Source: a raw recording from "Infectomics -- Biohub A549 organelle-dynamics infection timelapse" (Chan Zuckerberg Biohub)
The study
The archive films live A549 human lung adenocarcinoma cells carrying fluorescent reporters, in 3D over time, on a combined label-free and light-sheet microscope (Mantis), uninfected or infected with Zika or Dengue virus. With this marker there are 30 Zika fields (wells B5, B6, C5, C6, D5) and 6 uninfected fields (well D6).

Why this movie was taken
It is one field of that collection, not chosen for what it shows, and may be uneventful. Cells received Zika virus at MOI 5. Left, fluorescence: green is G3BP1, a cytosolic protein that gathers in stress granules; magenta is pAL17, a viral infection reporter. From general knowledge, not the record, such sensors are anchored in the endoplasmic reticulum and move into the nucleus once cut by the viral protease. Right, label-free phase of the same field, one plane. 55 frames, 30 min apart, 3 to 30 h after infection (taking the archive's 'hours post perturbation' as the first frame); 0.227 µm per pixel. Fluorescence is a projection that may miss part of the cells' depth, shown at gamma 0.7 with fixed contrast; the brightest parts can saturate. Bleaching, drift and focus are uncorrected. Fields of one well can overlap.

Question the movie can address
Do G3BP1 distribution, reporter location and cell appearance change over the recording, and if so when and in which cells?

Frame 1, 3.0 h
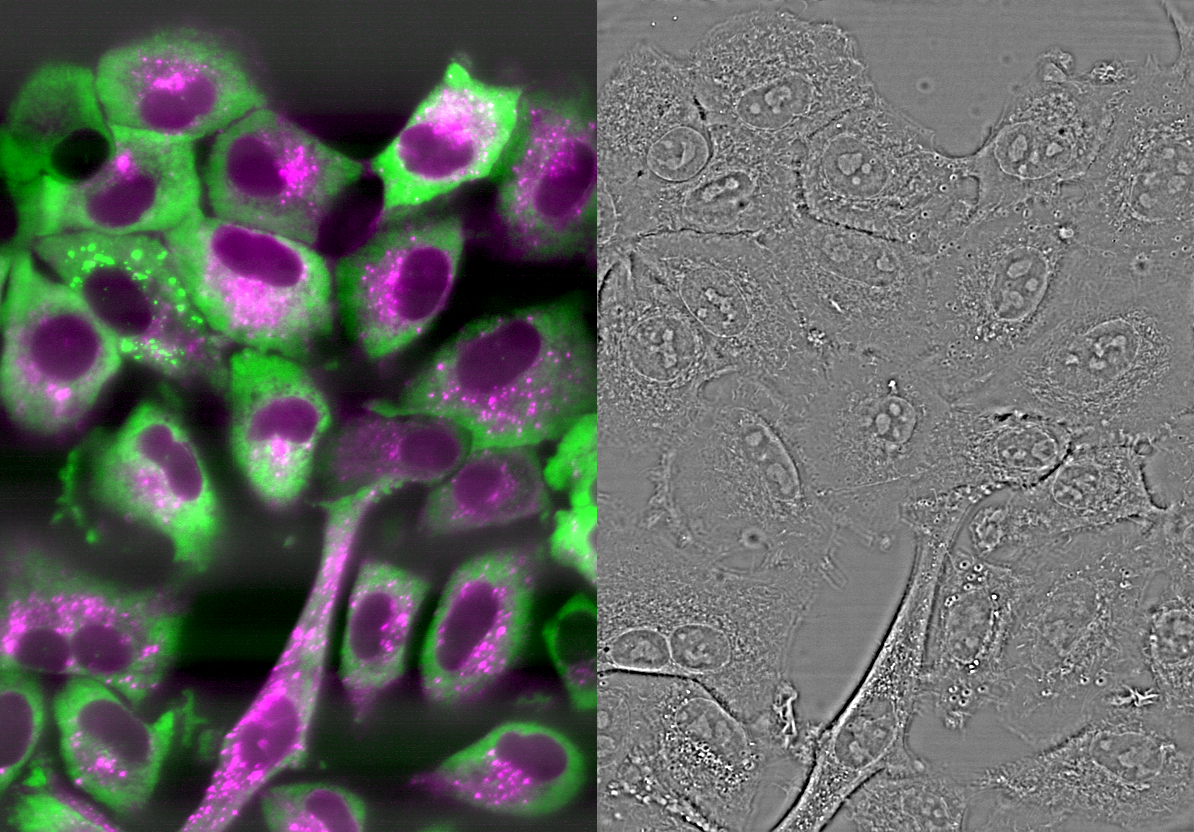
These A549 lung epithelial cells are still mostly in an unstressed, translating state three hours after receiving Zika virus. G3BP1 is an RNA-binding protein that normally stays dispersed in the cytosol. When translation initiation stalls, for example after PKR senses double-stranded viral RNA, it condenses with untranslated mRNA into stress granules. Flaviviruses replicate on ER membranes and are known to counter this response. Their NS2B-NS3 protease should also cut pAL17, releasing its fluorescent part into the nucleus, so the two reporters can compare host stress with viral protein activity.

In nearly every cell G3BP1 fills the cytoplasm and is excluded from the nucleus, while pAL17 lies beside the nucleus as haze and bright puncta, probably ER plus some Golgi or lysosomal material. Nuclei carry only a weak pAL17 signal, a baseline that gives no clear sign of cleavage. Phase shows spread cells with intact nuclei and distinct nucleoli.

One cell in the upper-left cluster differs: its G3BP1 has condensed into many cytoplasmic granules, leaving the surrounding cytosol depleted. With no nuclear pAL17 rise there, this could be an early response to virus or unrelated stress. Expression varies widely; one cell appears to lack pAL17 almost entirely, so its infection could go unreported.

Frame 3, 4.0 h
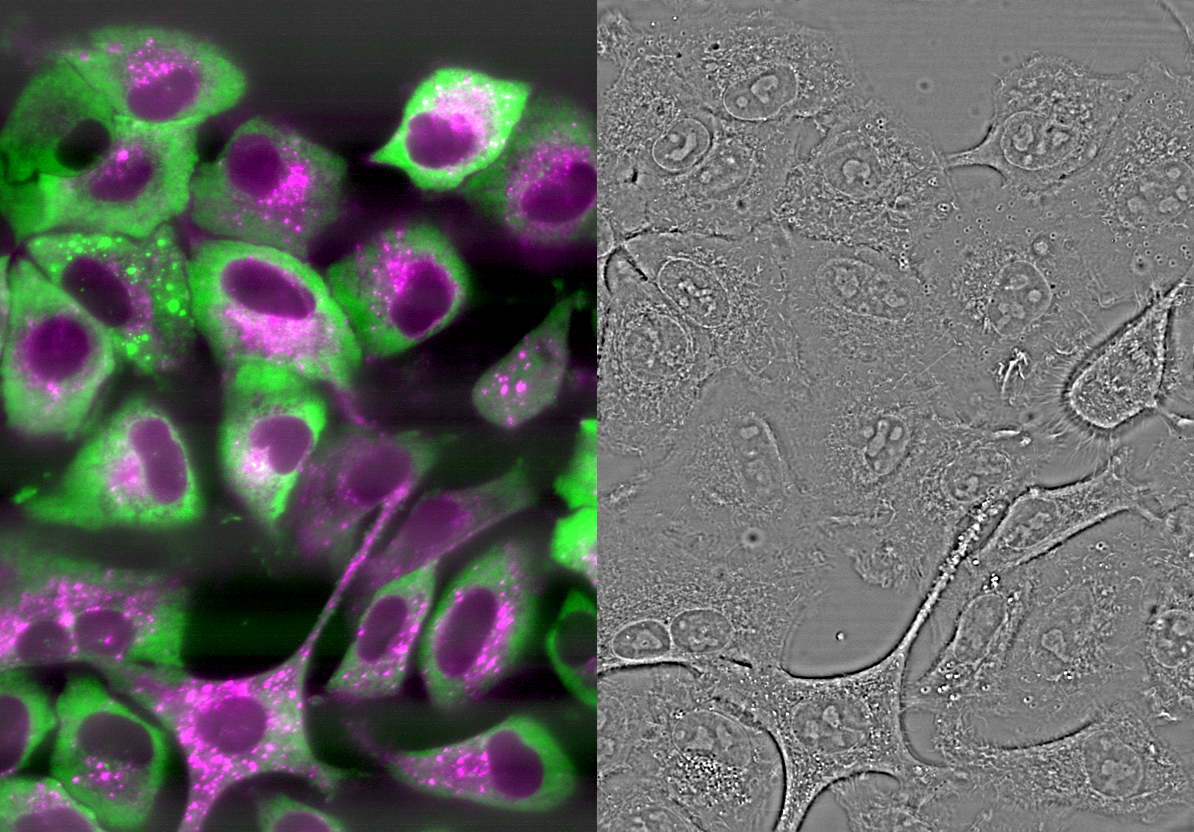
One cell in the right half of the field is probably entering mitosis. It was flat, with a clear nucleus at 3.0 h. By 3.5 h its nucleoli had become hard to make out, and it has now contracted into a compact body with a refractile edge and retraction fibres. G3BP1 is no longer excluded from a distinct nuclear area, as expected if the nuclear envelope has broken down. Any nuclear signal here would therefore not report protease cleavage. Stress-induced retraction is possible until division is seen.

The granule-bearing cell keeps its G3BP1 condensates in similar number, but they are shrinking: the area of bright condensate falls by about a quarter between 3.0 and 4.0 h. Slow dissolution fits this better than fusion, so the stress response may be easing. Its neighbours form no granules, and pAL17 shows no clear nuclear gain in any interphase cell.

The elongated cell is remodelling its cytoskeleton: its body spreads into several arms while its long process thins to a strand, which looks like ordinary motility.

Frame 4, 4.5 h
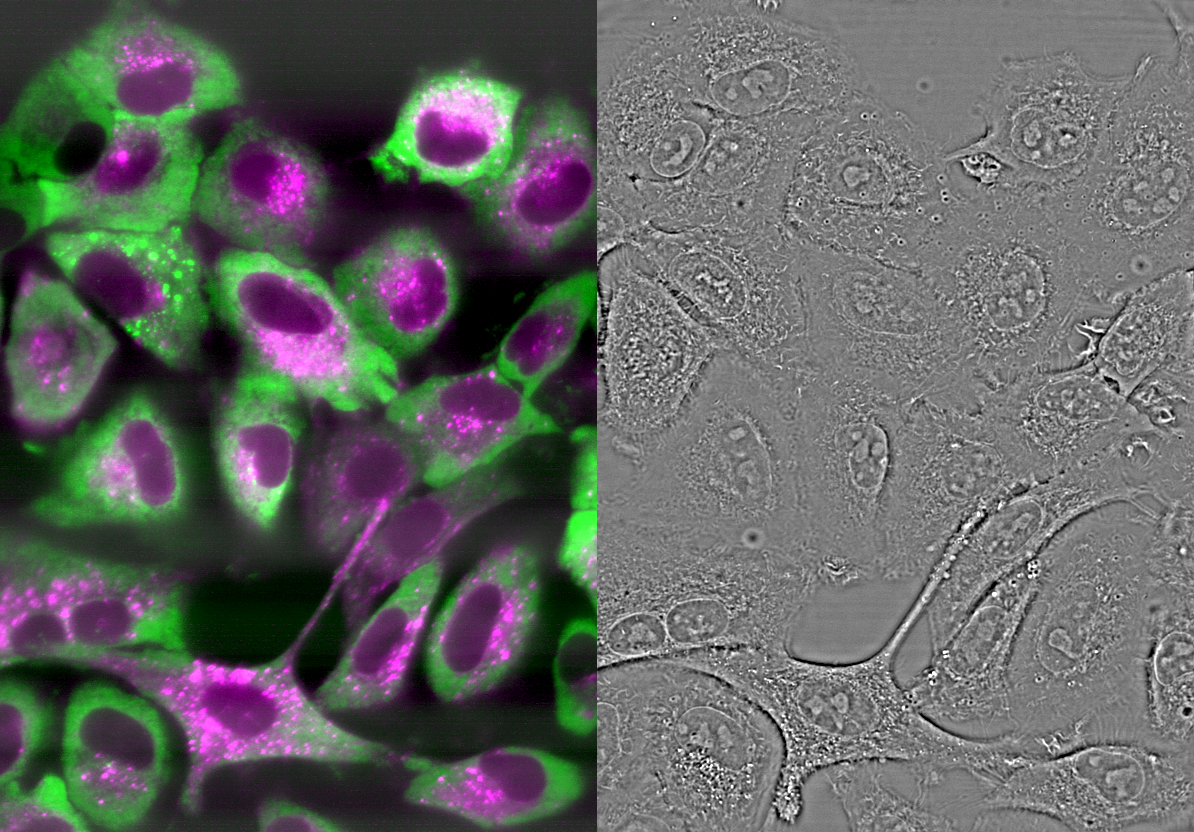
The suspected mitotic cell has divided, so the rounding was mitosis rather than stress retraction. Where the single compact body was, two adjoining daughters now spread in the right half of the field. Each has rebuilt a nucleus that excludes G3BP1, so within 30 minutes the cell has passed through chromosome separation and nuclear envelope reassembly. Neither daughter has obvious stress granules, and pAL17 has returned beside the nuclei, so division left no false cleavage signal.

A second cell, at the left edge below the granule-bearing cell, is probably entering mitosis: its nuclear outline and nucleoli have vanished in phase, G3BP1 has spread into the former nuclear area, and its margins have pulled in. Early exposure to virus has evidently not stopped cycling across this field.

The granule-bearing cell keeps its condensates, now concentrated toward one side amid diffuse G3BP1; their large size is less obvious, which fits continued remodelling. No interphase cell shows convincing nuclear pAL17 gain.

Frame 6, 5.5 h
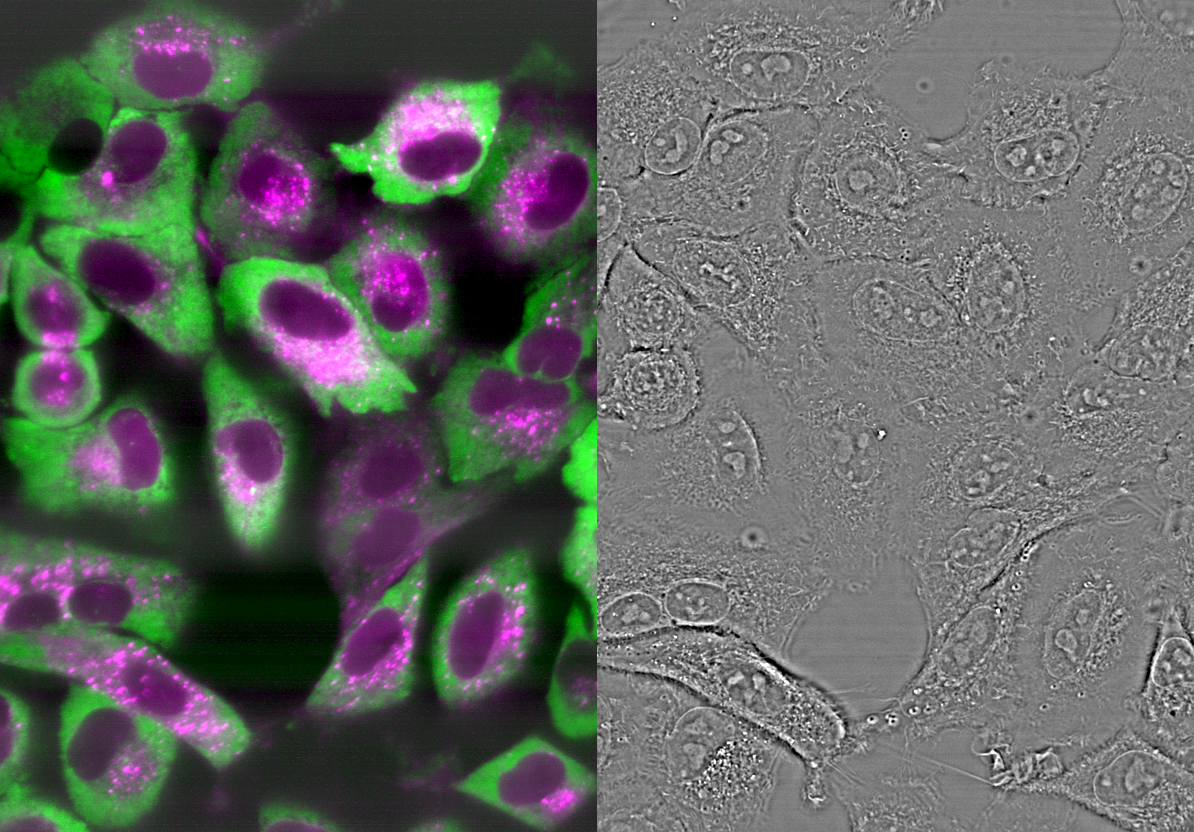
The granule-bearing cell has dissolved its stress granules. They had shrunk to little more than half their starting area by 4.5 h; by 5.0 h only traces were left, and G3BP1 is now smooth throughout the cytoplasm. A slow decline ending in near-complete disassembly within 30 minutes suggests mRNAs have been released and translation is probably recovering. Relief of a transient stress would explain this, as would viral antagonism. With no nuclear pAL17 gain there, the movie does not favour infection as the cause. PKR-driven granules can also recur, so the cell is worth following.

The second suspected mitosis is confirmed. The left-edge cell was rounded and constricted at 5.0 h, and its two daughters now exclude G3BP1 from re-forming nuclei. pAL17 concentrates where they meet, probably in membranes gathered beside the cleavage site; central puncta may simply overlie the nuclei.

The elongated cell has withdrawn its thin upper process and then its right-hand arm, becoming a compact spindle, consistent with adhesion release and actomyosin contraction during motility.

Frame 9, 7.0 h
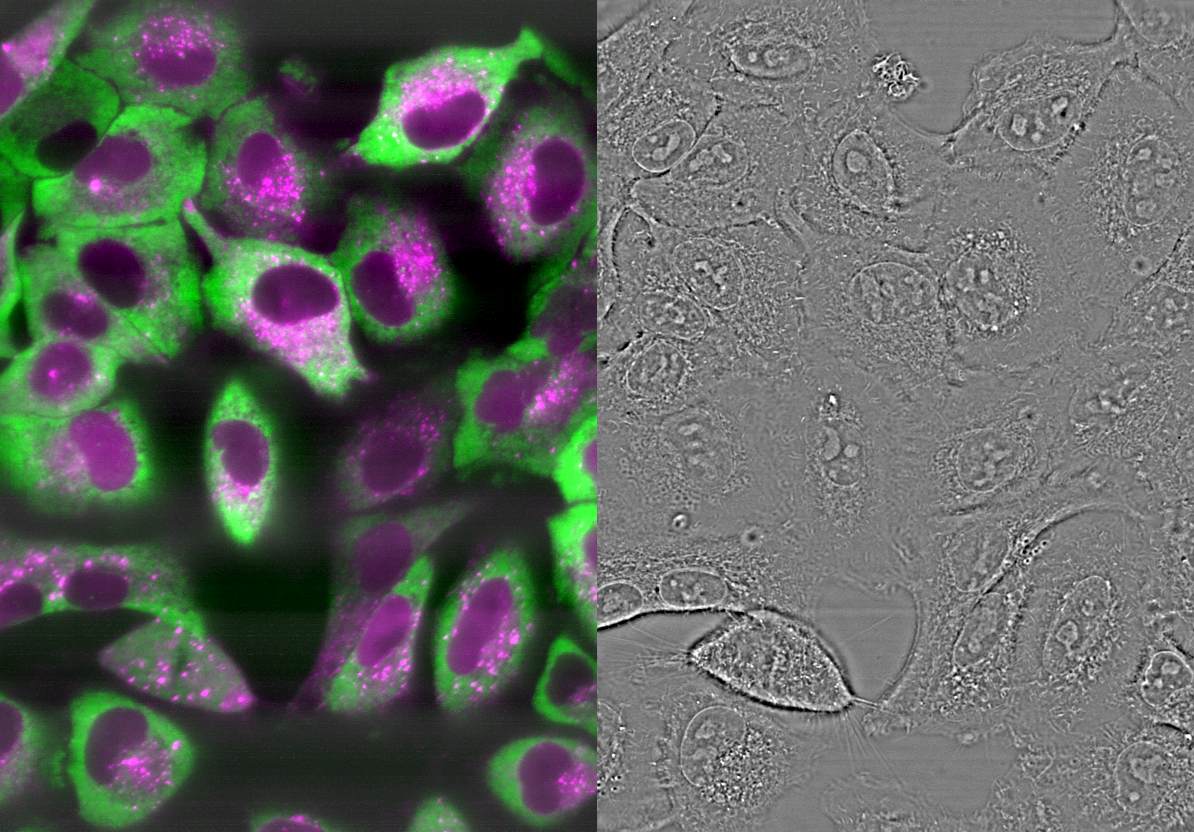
The first plausible signs of viral protease activity appear, in separate parts of the field. In the cell just below the left-edge daughters, nuclear pAL17 rises step by step from 5.5 to 7.0 h, to about twice its starting level, while the haze beside the nucleus fades. That reciprocal shift is what release from ER membranes would produce, and the nucleus continues to exclude G3BP1, so envelope breakdown does not explain it. G3BP1 forms no granules there; if this is infection, viral protein activity is starting without a visible stress response. At lower right the spindle-shaped cell's nuclear pAL17 also nearly doubles, but within one 30-minute step, and its larger neighbour gains less. Because these two cells brighten together, the rise needs to persist before it counts. Most nuclei stay at baseline.

The puncta-rich cell at lower left is probably in mitosis. It spread a broad front and still had a clear nucleus at 6.5 h, then rounded into a refractile body with retraction fibres and no nuclear outline. A narrow G3BP1-poor band across it may be the metaphase plate.

The left-edge daughters have flattened against their neighbours, and the former granule-bearing cell remains granule-free.

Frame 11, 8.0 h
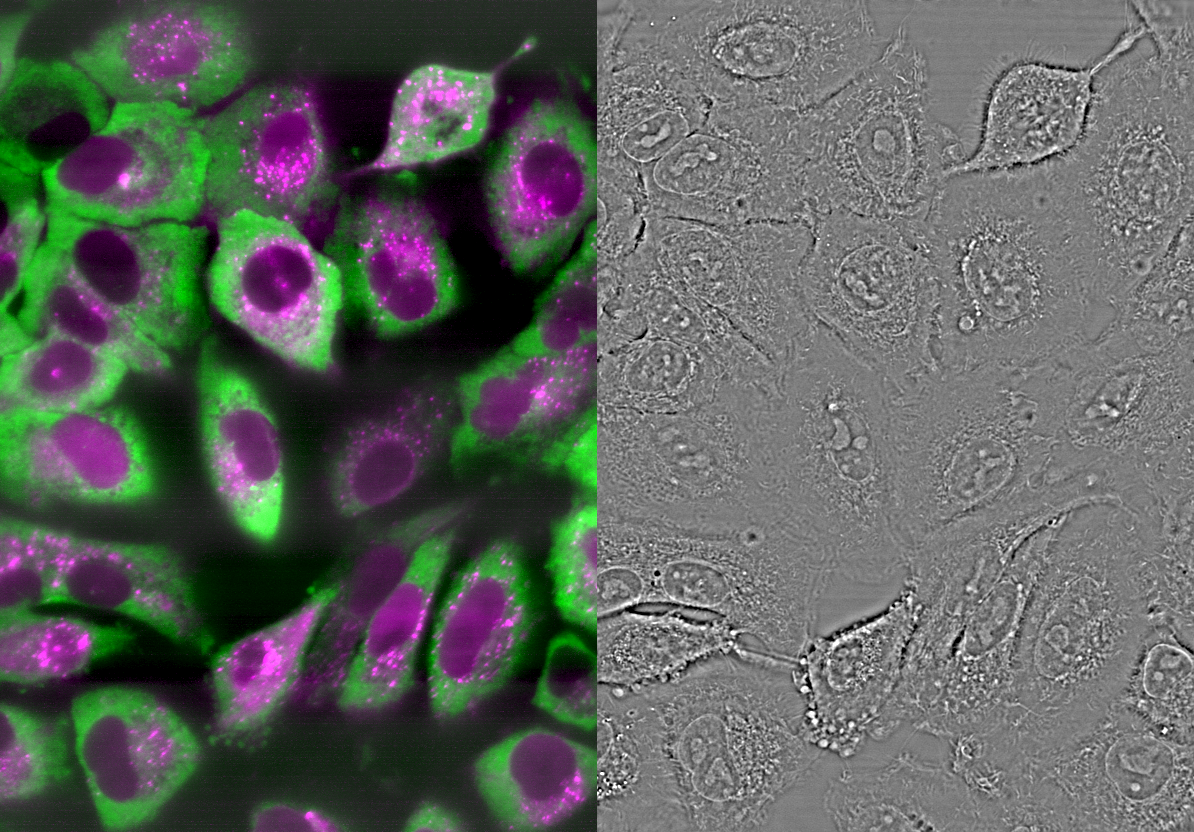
The puncta-rich cell has completed division, supporting the earlier reading of its G3BP1-poor band as a metaphase plate. By 7.5 h it had become two rounded daughters. By 8.0 h both are spreading, still linked by a thin strand that is probably the intercellular bridge awaiting abscission. The right daughter has blebs along its margin, common as the cortex relaxes and re-adheres after division. Its new nucleus excludes G3BP1, and pAL17 has gathered beside it.

The bright cell at the upper right is probably the next to enter mitosis. It kept a distinct nucleus at 7.5 h, then contracted between two tethers within 30 minutes. G3BP1 now surrounds a ragged central area with no smooth nuclear border, as condensed chromosomes would leave after envelope breakdown.

The candidate infected cell below the left-edge daughters keeps gaining nuclear pAL17, and it is no longer alone. The spindle-shaped cell at lower right and its larger neighbour have held the gain they made at 7.0 h, so viral protease activity is plausible in all three. None of them, and no other cell, shows clear stress granules.

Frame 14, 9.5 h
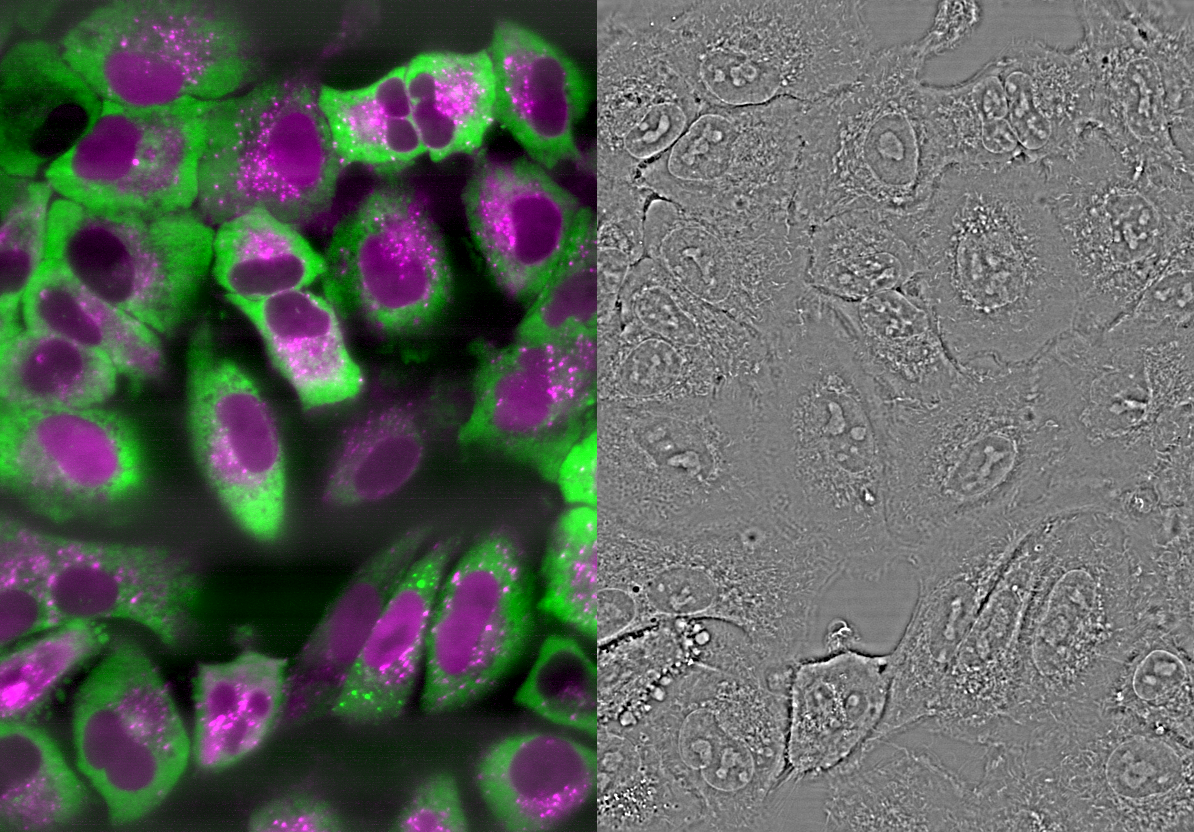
Stress granules have returned to the field, in the spindle-shaped cell at lower right whose nuclear pAL17 nearly doubled at 7.0 h and has held since. Its G3BP1 was smooth at 8.5 h, formed distinct cytoplasmic granules by 9.0 h and now leaves less G3BP1 diffuse, so translation initiation has probably stalled. The reporter shift came about two hours before the granules, as expected if viral protease activity comes first and dsRNA sensing through PKR follows, though unrelated stress remains possible. The candidate infected cell below the left-edge daughters keeps its nuclear pAL17 without granules, so the two signals need not go together. Nuclear pAL17 is also creeping up in several other cells, including the spindle cell's larger neighbour and cells at the right and upper middle, so presumed infection is becoming visible across the field.

The upper-right mitosis is confirmed, with two daughters by 8.5 h. The central cell and a cell at the right also rounded by 8.5 h and had divided by 9.0 h. All these daughters have rebuilt G3BP1-excluding nuclei. The upper-right pair's nuclei look lobed, perhaps from uneven nuclear reassembly. None shows clear granules, so much of the population is still cycling.

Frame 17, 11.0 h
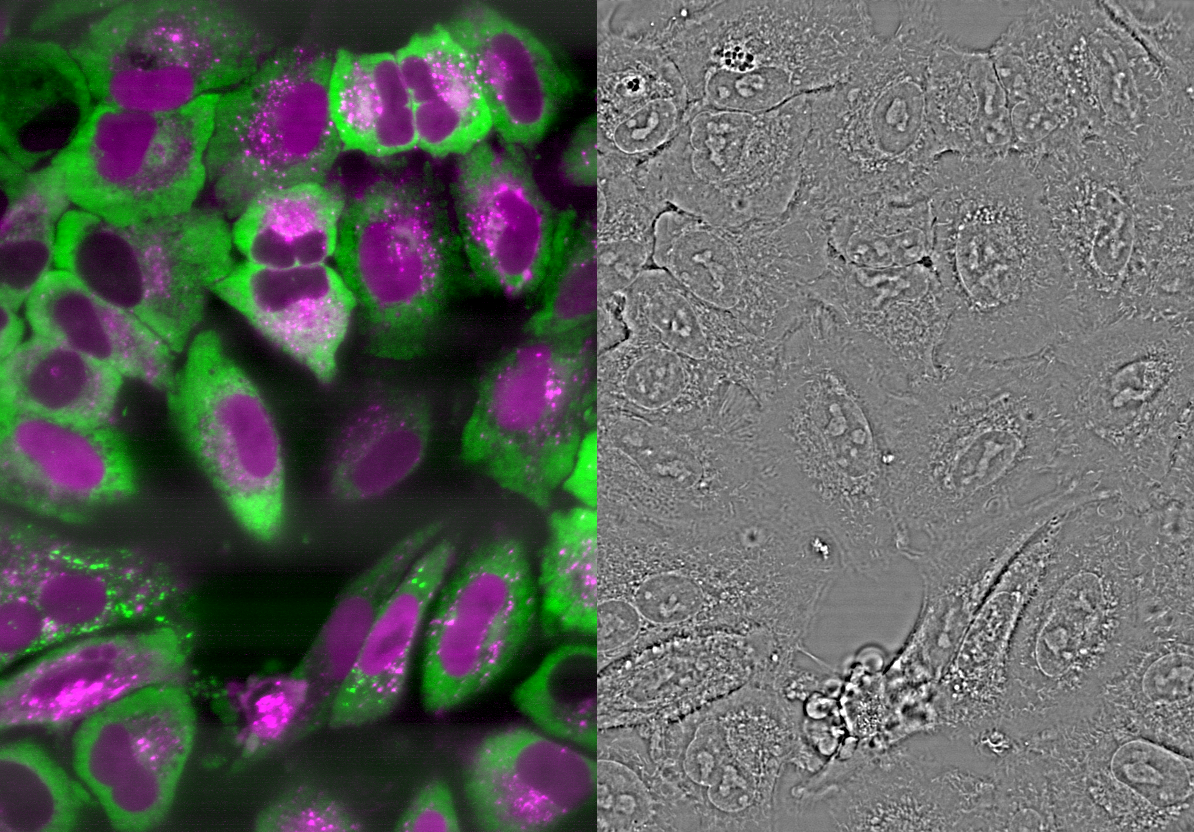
The first clear death in this field occurs in the compact, angular cell left of the granule-bearing spindle cell, which is one of the two daughters born by 7.5 h from the puncta-rich cell. It stretches into a spindle by 10.5 h, then collapses within 30 minutes into a blebbing, fragmented mass with concentrated pAL17 and little diffuse G3BP1. Blebbing suggests apoptosis, but nothing identifies infection as the trigger; no stress granules preceded it.

A second granule response begins in the broad left-side cytoplasm holding two nuclei, either one binucleate cell or two touching cells. G3BP1 is smooth there at 10.0 h, condensed at 10.5 h and more so at 11.0 h, with the cytosol depleted between granules, so translation initiation has probably stalled. Nuclear pAL17 climbs slowly over the same period, starting just before the granules, so virus sensing is plausible though unproven. The spindle cell keeps its granules, making its response more sustained than the transient early one.

Two upper-left neighbours, one lacking pAL17, develop tight vesicle clusters in phase, and one cluster excludes G3BP1. Zika can cause vacuolation, but lipid droplets or engulfed debris are alternatives. In the cell below them G3BP1 forms a faint ring beside an indented nucleus.

